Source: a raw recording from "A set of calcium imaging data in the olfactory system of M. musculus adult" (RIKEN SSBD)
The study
Two-photon GCaMP imaging in living adult mice of sensory neurons, their axon terminals in olfactory bulb glomeruli, and mitral/tufted cells, comparing activity during nasal airflow and during odors at several dilutions.

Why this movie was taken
It is one trial of a concentration series that also has blanks and acetophenone mixtures. Olfactory bulb of a tracheotomized mouse; GCaMP3 in mitral/tufted cells (dendrites in glomeruli, inferred). Odor: mixture containing guaiacol, 1:100 (inferred from file label; proportions unknown). Artificial sniffing, one cycle per 0.6 s (inferred). Stimulus times are not recorded; onset at about 55 s is inferred from sampled trials of the series, offset unknown. Both panels show the same 509 x 24 µm strip, 0.66 µm per pixel. Top: fluorescence, gray. Bottom: dF/F against the mean of 48-53 s: black no change, red +30%, yellow +80%, white +150% or more, blue -25%, cyan -50%. 207 frames, each the mean of 3 scans, 0.106 s apart, 48.0 to 69.8 s of a 73 s recording. Smoothed; no motion or bleaching correction, so drift or bleaching can mimic change. Not selected for content; may be uneventful.

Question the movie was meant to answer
Does fluorescence along the strip change around the odor period or with the sniff cycle, and if so where, when and in which direction?

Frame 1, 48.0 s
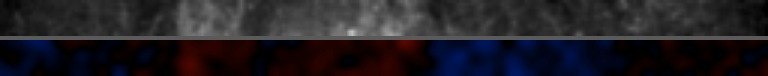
Mitral and tufted cells, the output neurons of the olfactory bulb, are seen here mainly through their apical dendrites, which branch into tufts inside glomeruli. Each glomerulus gathers axons from sensory neurons expressing one odorant receptor. Those axons release glutamate onto the tufts, while periglomerular and short-axon cells shape the response through inhibition. GCaMP3 reports the resulting dendritic calcium, with a lag of tenths of a second. Because the trachea is cannulated, a pump rather than breathing draws air through the nose. In other work, airflow alone can drive some glomeruli, partly through mechanosensitive receptor neurons, so the guaiacol mixture will probably arrive on top of an already rhythmic input.

At this moment, before the inferred odor onset, the network is in its airflow-only state. Two brighter stretches, about 45 and 105 µm wide, are probably densely labelled tufts of separate glomeruli; the dimmer flanks may be sparser neuropil or weakly expressing glomeruli. Calcium in the bright stretches sits modestly above its 48–53 s mean, while a neighbouring zone sits slightly below. This patchwork fits glomeruli at different phases of the sniff cycle, but a single frame cannot separate that from spontaneous activity, slow drift or noise. Repetition every 0.6 s would support sniff coupling.

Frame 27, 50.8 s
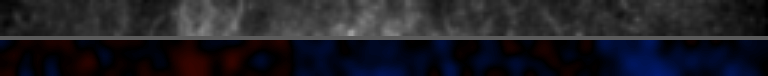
The airflow-driven network is already cycling once per sniff, and the two bright glomerular tufts rise together, roughly opposite to the dimmer neuropil beside the wider one. Tuft calcium peaks near 48.4, 49.1, 49.7 and 50.3 s and dips near 48.2, 48.8, 49.4 and 50.0 s, a spacing of about 0.6 s. The dim zone, roughly 200 µm long, peaks near 48.2, 48.8, 49.4 and 50.0 s, when the tufts are low. By 50.8 s the narrower tuft is slightly above its mean while the wider one sits just below.

These swings are small, about 10–17% from trough to peak, but coherent across whole tufts and repeated cycle after cycle, which excludes pixel noise as the sole cause. Around 50–51 s the far part of the dim zone also drifts about 5% below its mean beneath its rhythm. Glomeruli with different sniff-phase preferences, or lateral inhibition, could oppose each other this way. The sparse flank beyond the narrower tuft shows almost no rhythm, so the oscillation is local. The tufts hold their lateral position, though movement in depth remains possible.

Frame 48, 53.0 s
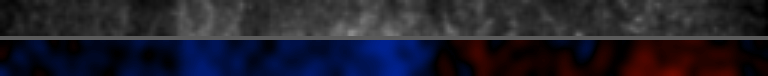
The two tufts continue to alternate with the dim neuropil beside the wider one at the 0.6 s sniff period, before the inferred odor onset. Tuft calcium is below its mean near 51.2, 51.8, 52.3 and 53.0 s and above it near 50.9, 51.5, 52.1 and 52.7 s. The dim zone does nearly the reverse, leading or trailing the tufts by a little less than half a cycle.

Airflow probably drives the tufts rhythmically through sensory-neuron glutamate, with the dim zone's glomeruli preferring another phase or being laterally inhibited. The tufts drop from above to below their mean in about 0.3 s, which GCaMP3 can follow: its calcium-release half-time is about 0.46 s at 20 °C but works out near 0.13 s at 37 °C (PMC4630588), so the true swings are probably larger than the 10–17% seen. Pump-linked tissue movement is a weaker explanation than a neural one. Lateral displacement over these seconds is only about 0.1 µm, the fine dendritic pattern is the same at peak and trough, and the flank beyond the narrower tuft barely oscillates. A small tilt in depth still cannot be excluded.

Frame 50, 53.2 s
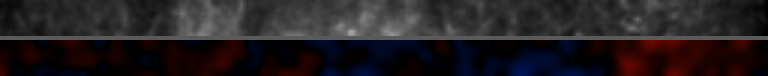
The two bright tufts are leaving the low phase of their cycle, still before the inferred odor onset. Both stay 5–10% below their mean at 53.0 and 53.1 s. By 53.2 s the narrower one is slightly above its mean and the wider one is almost back to it, a timing that fits the 0.6 s airflow rhythm. Nearly all of this recovery falls within about 0.1 s, as a fresh burst of sensory-neuron glutamate could produce. The sparse flank beyond the narrower tuft changes by only about 3%, close to its frame-to-frame noise, so the upswing is not a shared movement of the whole strip.

The dim neuropil is not one unit. Its part nearer the wider tuft slips from slightly raised to slightly below its mean, while a far stretch about 80 µm wide stays 6–9% raised throughout. Both parts swing at nearly the same sniff phase, so the difference is one of level: the far stretch has been drifting upward for about two seconds, before any odor. That stretch may hold a separate glomerulus whose airflow response is slowly changing, though a slow local focus drift is possible.

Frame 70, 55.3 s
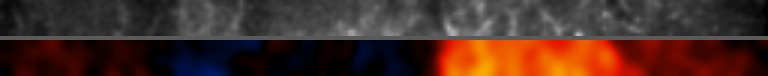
A sharply bounded population of mitral/tufted dendrites next to the wider tuft has begun a strong calcium response, coinciding with the inferred odor onset. Until 55.2 s this formerly dim neuropil swung weakly around its mean, roughly opposite the tufts and in step with the 0.6 s cycle. By 55.3 s a stretch about 120 µm wide has risen roughly 40–55%, and its branching processes have brightened. Guaiacol, or another mixture component, probably activates receptors feeding one large glomerulus or two adjacent ones, whose axons then release glutamate onto these dendrites.

The rise comes at the phase when this zone rose weakly at 54.2 s, so the odor may be arriving with an inhalation. Its size and crisp edges argue against movement as the main cause. The narrower tuft is no lower than in earlier troughs, so there is no clear new inhibition, and the far stretch stays within its previous range. The zone's dimness now looks more like low resting calcium than sparse labelling.

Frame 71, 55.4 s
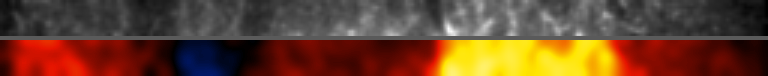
The odor response is growing within its original borders, and a second group of dendrites is joining. Calcium in the strongly responding zone climbs from about 40–55% to 70–95% above its mean in 0.1 s, while its edges stay put. This fits continued glutamate release within the same glomerulus or pair, without obvious spread to neighbours. GCaMP3 lag means this still-rising signal probably trails the synaptic input.

At the opposite end of the strip, about 50 µm of the sparse flank jumps from barely raised to roughly 30%. Low affinity does not explain its lag well: in other trials of the series this flank responds just as strongly at 1:8100, and weakly even in a blank, probably to residual odor. A slower route to its receptors is as likely. The narrower tuft stays below its mean, which matches its cycle phase and needs no new inhibition. The wider tuft, low at the matching phase at 53.0 s, is instead 10–15% raised, possibly by weak odor drive. The far stretch barely changes.

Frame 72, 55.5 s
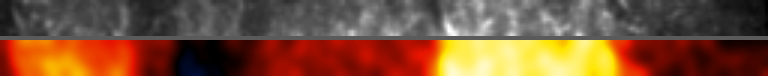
The second odor-responsive group is now filling out into what looks like a whole glomerulus, about 0.1–0.2 s behind the first. Calcium in this flank climbs to roughly 40–60% above its mean, and the active region widens from about 50 to 80 µm as its part nearer the narrower tuft catches up. Fine processes brighten along that border, so the initial 50 µm was probably only its leading part. Slower odor access or slower receptor kinetics could explain the lag; weak affinity is less likely, because this group responds fully to much more dilute odor in other trials. The uneven rise may reflect differently timed inputs, or simply parts with different dendrite density crossing the visible range.

The first responsive zone reaches roughly 90–125% within unchanged borders, so calcium entry still outpaces its removal. Between the two responders, the narrower tuft returns to its mean, as it did after its low phase near 53.1 s. That suggests its airflow rhythm continues without obvious odor drive so far. The wider tuft remains modestly raised, at about 20%.

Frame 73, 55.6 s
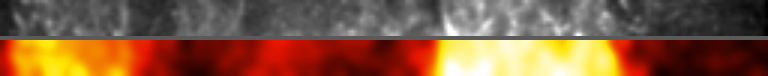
Both odor-driven groups of dendrites are still accumulating calcium, but the stronger one is probably nearing its plateau. It rises from roughly 90–125% to 105–140% above its mean, a smaller step than at 55.3–55.4 s, and some spots approach the top of the scale. Glutamate-driven calcium entry may be falling closer to the rate of removal, or GCaMP3 may be catching up. The second group climbs to about 55–80% within its 80 µm extent, strongest in the part that led, which suggests that unevenness is more than a timing difference.

The narrower tuft moves from its mean to about 13% above it. The upswing comes on schedule, four airflow cycles after 53.2 s, but that earlier one reached only 3–5%, so weak odor drive may be starting on top of the airflow rhythm. Within the wider tuft, the margin nearest the narrower one rises to 25–30% while the rest slips to about 15%, so it may contain more than one glomerulus. The far stretch falls back toward its mean, showing no sustained recruitment. These small shifts could still involve movement.

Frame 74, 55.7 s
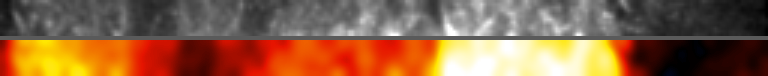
The wider bright tuft now appears to be joining the odor response, about 0.4 s after the first glomerular zone. Its calcium rises across nearly all of its 105 µm, from about 10–30% to 35–50% above its mean in 0.1 s. This is the tuft's usual high phase of the airflow cycle, but the level well exceeds its earlier swings of 10–20%. Odor-driven glutamate probably adds to the airflow input here, perhaps through a less sensitive receptor. Both halves now rise together, which weakens my suggestion of two glomeruli. The rise is no stronger toward the neighbouring responder, arguing against stray fluorescence, but such a synchronous step could include tissue movement.

The first zone creeps further into the top of the scale, and the second group stays near 55–85%, so its rise is slowing. The narrower tuft remains only slightly raised. The far stretch slips to or just below its mean, opposite the tufts as before odor, so new inhibition is not required.

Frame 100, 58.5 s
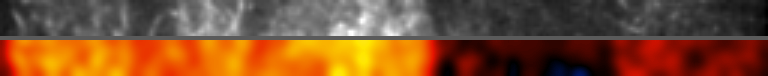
The odor response splits into a brief and a sustained form, and the sustained glomeruli fire in strong bursts at the sniff rate. The first responding zone stays near its peak until about 56.4 s, falls to roughly 80% above its mean by 56.7 s and 30% by 57.5 s, and is near its mean by 58.5 s, its branches dim again. Meanwhile the wider tuft, across a sharp border, leaps to about 95% by 55.9–56.0 s and then cycles every 0.6 s, with bursts of roughly 110, 100, 95 and 75% separated by troughs of 70, 65, 60 and 45%. The narrower tuft is recruited at 56.0–56.3 s, about 0.6 s after the first zone, reaches 65%, and cycles about 0.2 s behind the wider one, although the two rose together before odor. The second group peaks near 85% and declines to 50–60% with a smaller ripple.

Each burst probably reflects one inhalation's glutamate release, timed differently in each glomerulus. Movement or bleaching would not silence one glomerulus while its neighbour stays active. The early zone's sensory neurons may adapt, or inhibition recruited by the neighbours may cut its input. The second group's persistence argues that odor is still present. The far stretch ripples between about 5 and 18%, continuing an upward drift that began before odor.

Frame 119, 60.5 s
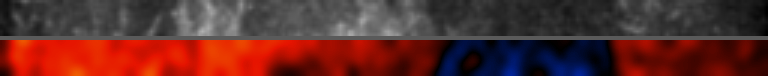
The sustained glomeruli are slowly losing their odor response while the sniff rhythm continues on top. Calcium in the second group eases from about 50–55% to 32–45% above its mean, perhaps through sensory-neuron adaptation. The wider tuft's bursts shrink from roughly 65% at 58.9 s to 45% at 60.1–60.2 s, and its troughs from 35% to 17% at 60.5 s. The narrower tuft follows each burst by about 0.2 s, with highs near 58.6, 59.1, 59.7 and 60.3 s and lows near 58.9, 59.4 and 60.1 s. Compared with the pre-odor cycle, the narrower tuft peaks about 0.15 s earlier and the wider one has moved by about half a cycle, so odor has retimed both. Different receptor delays or inhibition late in each cycle could do this; a shared movement would not shift them by different amounts.

The early zone slides to about 4% below its mean within its old borders, and its airflow rhythm, about 5% either side before odor, is no longer detectable. This is consistent with after-inhibition or desensitized input. The far stretch rises rhythmically to 20–25%; because its level was drifting up before odor, weak recruitment is possible but not established.

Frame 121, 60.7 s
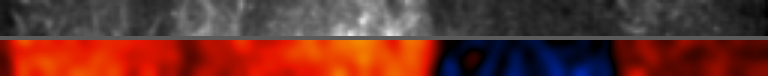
The wider tuft begins another calcium upswing of its odor-period rhythm, while the narrower tuft turns down. In about 0.2 s the wider tuft climbs from about 17% to 40% above its mean, nearly half of the rise by 60.6 s, and the dendrites nearest the early zone, which reach about 45%, brighten most. The narrower tuft eases from about 35% to 20%. This repeats the previous burst about one airflow cycle later, with the narrower tuft again turning down before its own delayed rise, so the two glomeruli peak at different sniff phases. The wider tuft probably receives a fresh burst of odor-driven glutamate, perhaps timed by receptor kinetics or by release from inhibition.

The early zone stays about 4% below its mean across the sharp border, neither rising nor sinking further, so it shows no spillover and no added suppression. The second group holds near 32–36%, and the far stretch stays near 13%. Such local change makes whole-strip movement unlikely, though a small tilt in focus remains possible.

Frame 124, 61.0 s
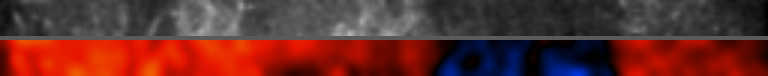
The two tufts pass through another part of their staggered cycle, with the narrower one again peaking about 0.2 s, or a third of a sniff, after the wider one. The wider tuft's calcium falls from about 40% at 60.7 s to 18% above its mean, slowly at first and mostly after 60.8 s, and its dendrites dim in place. Meanwhile the narrower tuft climbs from about 20% to 40% by 60.9 s and then eases to just over 30%. Glutamate release onto the wider tuft has probably lapsed between inhalations, perhaps with local inhibition shortening its burst, while the narrower tuft receives its next burst.

The far stretch rises with the narrower tuft, to about 23%, then eases, which fits its own airflow rhythm. The second group swells from about 36% to 44% and returns to 34%, so its drive is partly sniff-locked but relatively more tonic.

The early zone stays about 5% below its mean while its neighbour swings, so this low level follows no obvious fast inhibition from that tuft. More than halving in 0.3 s is compatible with GCaMP3 near body temperature, so movement is not needed to explain the fall.

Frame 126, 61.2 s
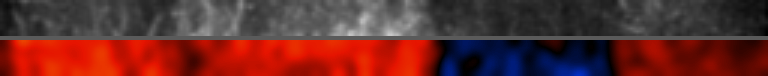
The wider tuft starts another calcium burst, one airflow cycle after the last, continuing its odor-period rhythm of about 0.6 s. Its trough comes at 61.1 s, at roughly 10–16% above its mean, slightly below the 17% low at 60.5 s. By 61.2 s calcium reaches about 28–32% across nearly the whole tuft, with almost all of the rise in the last 0.1 s. Sensory-neuron axons are probably releasing glutamate onto these dendrites together at one sniff phase.

The narrower tuft declines from about 32% to 20%, lowest along its border with the second group, and so keeps its delay behind the wider tuft. That delay could reflect different receptor latencies alone; inhibition between the two is possible but not shown.

The second group eases from about 34% to 31% and the far stretch to about 15%. The early zone still sits about 5% below its mean, unaffected by its neighbour's burst. A step confined to one glomerulus fits a burst of input better than a pump-linked focus shift, although a small tilt cannot be excluded.

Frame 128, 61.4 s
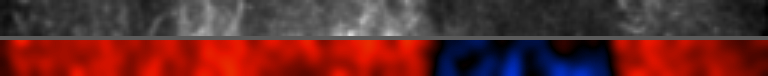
The odor-period rhythm turns over again: the wider tuft's calcium burst peaks and falls while the narrower tuft begins its own rise. The wider tuft reaches about 30–38% above its mean at 61.3 s, one airflow cycle after its 60.7 s high of about 40%, then drops to roughly 23% by 61.4 s. The narrower tuft stays near its low of 20% until 61.3 s, then climbs to about 27%. Sensory-neuron glutamate probably reaches the two glomeruli at different sniff phases.

The far stretch already rises to about 22% at 61.3 s, while the narrower tuft is still low. Its phase is therefore slightly earlier, by somewhat under 0.1 s on average over the odor period. Such staggered timing is hard to explain by one focus shift, though uneven tilt remains possible.

The second group drops from about 30% to 22%, below its previous trough of roughly 31%, either continued slow decay or the first sign that odor input is ending. The early zone stays about 5% below its mean, with no renewed odor response.

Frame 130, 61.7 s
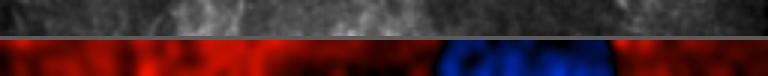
The odor response now appears to be ending: calcium falls in the wider tuft, the second group and, after a last peak, the narrower tuft. The wider tuft drops from about 23% above its mean to 16% by 61.5 s and 10% by 61.7 s, as expected on the falling side of its burst, and has already passed below its previous trough of about 14%. The second group slips from about 22% to 15%, its lowest level since the response began, without the upturn its sniff ripple would bring if drive were steady. Other odor trials of the series lose this group's response at nearly the same time whatever the dilution, so odor offset is probable, though its time is not recorded.

The narrower tuft peaks at about 29% at 61.5 s and then eases to 21%. The far stretch is already falling by then, from 23% to about 12%, supporting its slightly earlier phase.

The early zone becomes more uniformly low, about 8% below its mean. Because nearly the whole strip dims by 61.7 s, a small focus shift may contribute, so deeper inhibition is not established.

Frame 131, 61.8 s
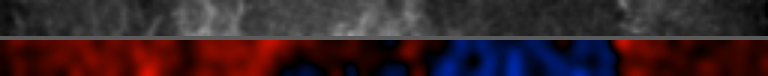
The wider tuft's calcium keeps falling when its next airflow-linked burst was due. It had risen to about 28% above its mean by 61.2 s, about one cycle ago, but now slips from about 10% to 4%, with small patches just below its mean. Odor-driven glutamate release onto these dendrites has probably weakened, most simply because the odor is clearing; receptor adaptation could contribute, and one missed rise cannot show that the odor has ended.

The narrower tuft eases from about 21% to 12%, as it did near 61.2 s, so it roughly keeps its phase. The second group declines to about 11% and the far stretch dips to about 8%. The early zone stays about 7% below its mean, giving no sign of deepening inhibition. The decline is shared but follows each glomerulus's own course, so a focus shift is not needed, though a small one could still contribute.

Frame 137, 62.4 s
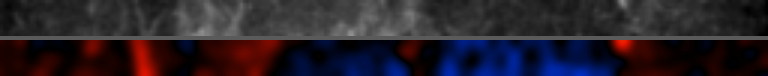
The odor response has largely drained from the strip, leaving mainly the airflow rhythm. The second group's calcium slides from about 11% above its mean to 4% by 62.2–62.4 s, consistent with odor clearance or receptor adaptation. One thin process between it and the narrower tuft stays about 20% raised. The same process declines slowly after odor in other odor trials but not in a blank, so it is probably a dendrite with prolonged calcium rather than a lateral shift.

The far stretch peaks near 12–14% at 61.9–62.1 s and the narrower tuft at about 18% at 62.1–62.2 s, before both decline to 3–5%. That lag supports the far stretch's earlier sniff phase and is awkward for a single focus shift.

The wider tuft's due burst shrinks to a pause near 4% around 61.8–62.0 s. It then sinks to about 2–4% below its mean while the narrower tuft peaks, so the two still differ in sniff phase. This low could be an airflow trough without odor drive or mild after-inhibition. The early zone slips to about 8–9% below its mean.

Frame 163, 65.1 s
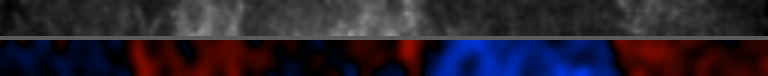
The strip has settled into a post-response state: the airflow rhythm persists in some glomeruli but has vanished from the early zone. The narrower tuft peaks about every 0.6 s, near 62.7, 63.3, 64.0 and 64.6 s, at 13–18% above its mean, with troughs near zero. The far stretch peaks slightly earlier each cycle, at 10–17%. The wider tuft swings only about 4% either side of its mean and now rises with the far stretch, at 63.2, 63.8, 64.4 and 65.0 s, whereas before odor it rose nearly opposite to it. Its retiming has therefore outlasted the odor response. The second group sinks to 2–3% below its mean, so its odor drive has ended.

The early zone falls from about 8% to 12–13% below its mean, within its old borders. Its pre-odor rhythm of about 5% either side is gone, although the glomeruli on both sides still cycle, so shared movement is unlikely to have produced it. In a blank trial this zone keeps its rhythm and shows no such low, which argues against bleaching. Lasting inhibition or desensitized receptors that no longer respond to airflow could explain it. The thin process eases from about 20% to 12%, and another at the wider tuft's edge stays raised, as slowly clearing calcium would.

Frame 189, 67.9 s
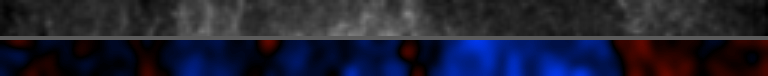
The bulb is back in an airflow-driven state, with no renewed odor response. The narrower tuft and the far stretch keep cycling about 6% either side of their levels, the tuft peaking near 65.8, 66.4, 66.9 and 67.6 s and the far stretch about 0.2 s earlier. The wider tuft cycles with the far stretch: at 65.6 and 66.1 s it is slightly raised while the narrower tuft is below its mean, and at 66.5 s they have swapped. Sniff-timed glutamate input probably persists in these glomeruli.

From about 67.3 s the wider tuft's rhythm weakens and its level slips, so that by 67.9 s both tufts are about 5% below their means, although the wider one was raised at the matching phase at 66.1 s. Weaker input to this glomerulus, renewed inhibition or a local focus shift could explain this; a general loss of airflow would have weakened its neighbours too. The thin process fades from about 12% to near its mean, as expected of slowly clearing calcium.

The early zone stays 12–13% below its mean with no detectable rhythm. Its depression has now lasted several seconds, so desensitized input or lasting inhibition remain possible, while bleaching fits poorly because a blank trial shows no such loss.

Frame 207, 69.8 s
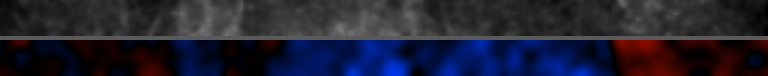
The bulb ends the movie in an airflow-driven state, but not quite the one it started from. The narrower tuft and the far stretch alternate at the sniff rate: the far stretch is highest at 68.0, 68.5, 69.2 and 69.8 s, the tuft at 68.2, 68.7 and 69.4 s. Swings are about 10% from trough to peak. The far stretch leads by nearly 0.2 s, approaching the pre-odor lead of about 0.24 s, so the closer timing seen around 61 s was probably specific to the odor period. Sniff-timed glutamate at different phases could explain it, though pump-linked tilt in focus could contribute.

The wider tuft nearly loses its rhythm and sinks from about 4% to 9% below its mean. The early zone eases from about 13% to 9–10% low, still without a clear rhythm, so the two now look alike. Because neighbouring glomeruli still cycle, airflow itself has not failed. In trials with more dilute odor the wider tuft also goes low and loses most of its rhythm after odor, then recovers, and a blank shows neither change. Reversible inhibition or desensitized input is therefore likelier than bleaching, though here it comes several seconds late and focus drift remains possible. The second group stays near its mean, with no renewed odor response.

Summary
Each mitral/tufted cell sends a dendritic tuft into a glomerulus, where sensory-neuron axons release glutamate and local interneurons inhibit. GCaMP3 reports the resulting dendritic calcium. From 48 to 55 s, pumped airflow accompanied 10–17% swings every 0.6 s: the two bright tufts rose together while the dim neuropil beside the wider one fell.

Between 55.2 and 55.3 s, at the inferred odor onset, the dim early zone rose steeply, reaching about 130% at 55.7–55.8 s. The opposite flank followed 0.1–0.2 s later, the wider tuft stepped up at 55.7–55.9 s, and the narrower tuft joined at 56.0–56.3 s. The wider tuft then burst once per sniff, with peaks near 110% and troughs near 65%, and the narrower tuft followed each burst by about 0.2 s. The early zone fell to its mean by about 59 s and then below it, while its neighbours stayed active. All odor-period elevation faded together from about 61.2 to 62.2 s. Airflow rhythms persisted to 69.8 s, except in the early zone and finally in most of the wider tuft, which ended 9–10% below their means.

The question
Yes, for both parts, within one trial. Fluorescence rises around the inferred odor onset in sharply bounded glomerular zones: the early zone (55.3 s), the flank (55.4 s), the wider tuft (55.5–55.9 s) and the narrower tuft (56.0–56.3 s). The early zone later goes 4–13% below its mean. A blank trial shows only a weak flank response, probably residual odor, and no lasting low, so drift, movement or bleaching would not explain these changes. Stimulus times are unrecorded and the mixture is undefined, so guaiacol itself and odor offset (probably near 61 s) remain inferred.

Sniff coupling is clear: both tufts, the early zone and the far stretch cycle at 0.60 s before odor, and the flank joins during odor. Phases and amplitudes change glomerulus by glomerulus, which fits neural coupling better than pump-linked movement, although small movement in depth is not excluded. The far stretch drifted upward before odor, so its recruitment is uncertain.

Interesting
1. The early zone fell from its peak to its mean between about 56.4 and 59 s while adjoining glomeruli stayed active, then stayed low and lost its airflow rhythm. Other odor trials show a similar fall, often followed by recovery of the rhythm, and a blank shows none. I am confident of the decline and lost rhythm, but not of whether sensory-neuron adaptation or inhibition causes them. Imaging axon terminals and blocking GABA receptors locally would help separate these.

2. The two bright tufts peaked together before odor but about 0.2 s apart during it: the wider one moved by about half a cycle, the narrower one by about a quarter. The two guaiacol dilutions examined show a similar lag (0.13–0.17 s); a blank keeps the tufts together. Odor may therefore retime each glomerulus separately. Confidence is fairly high for the shift, low for its cause. Pump-triggered averages, changed sniff rates and a calcium-insensitive reference fluorophore would test it.

3. The strongest responder was among the dimmest regions at rest, so its dendrites may have low resting calcium rather than sparse labelling. Confidence is low to moderate. A structural label or calibrated calcium measurement would decide.

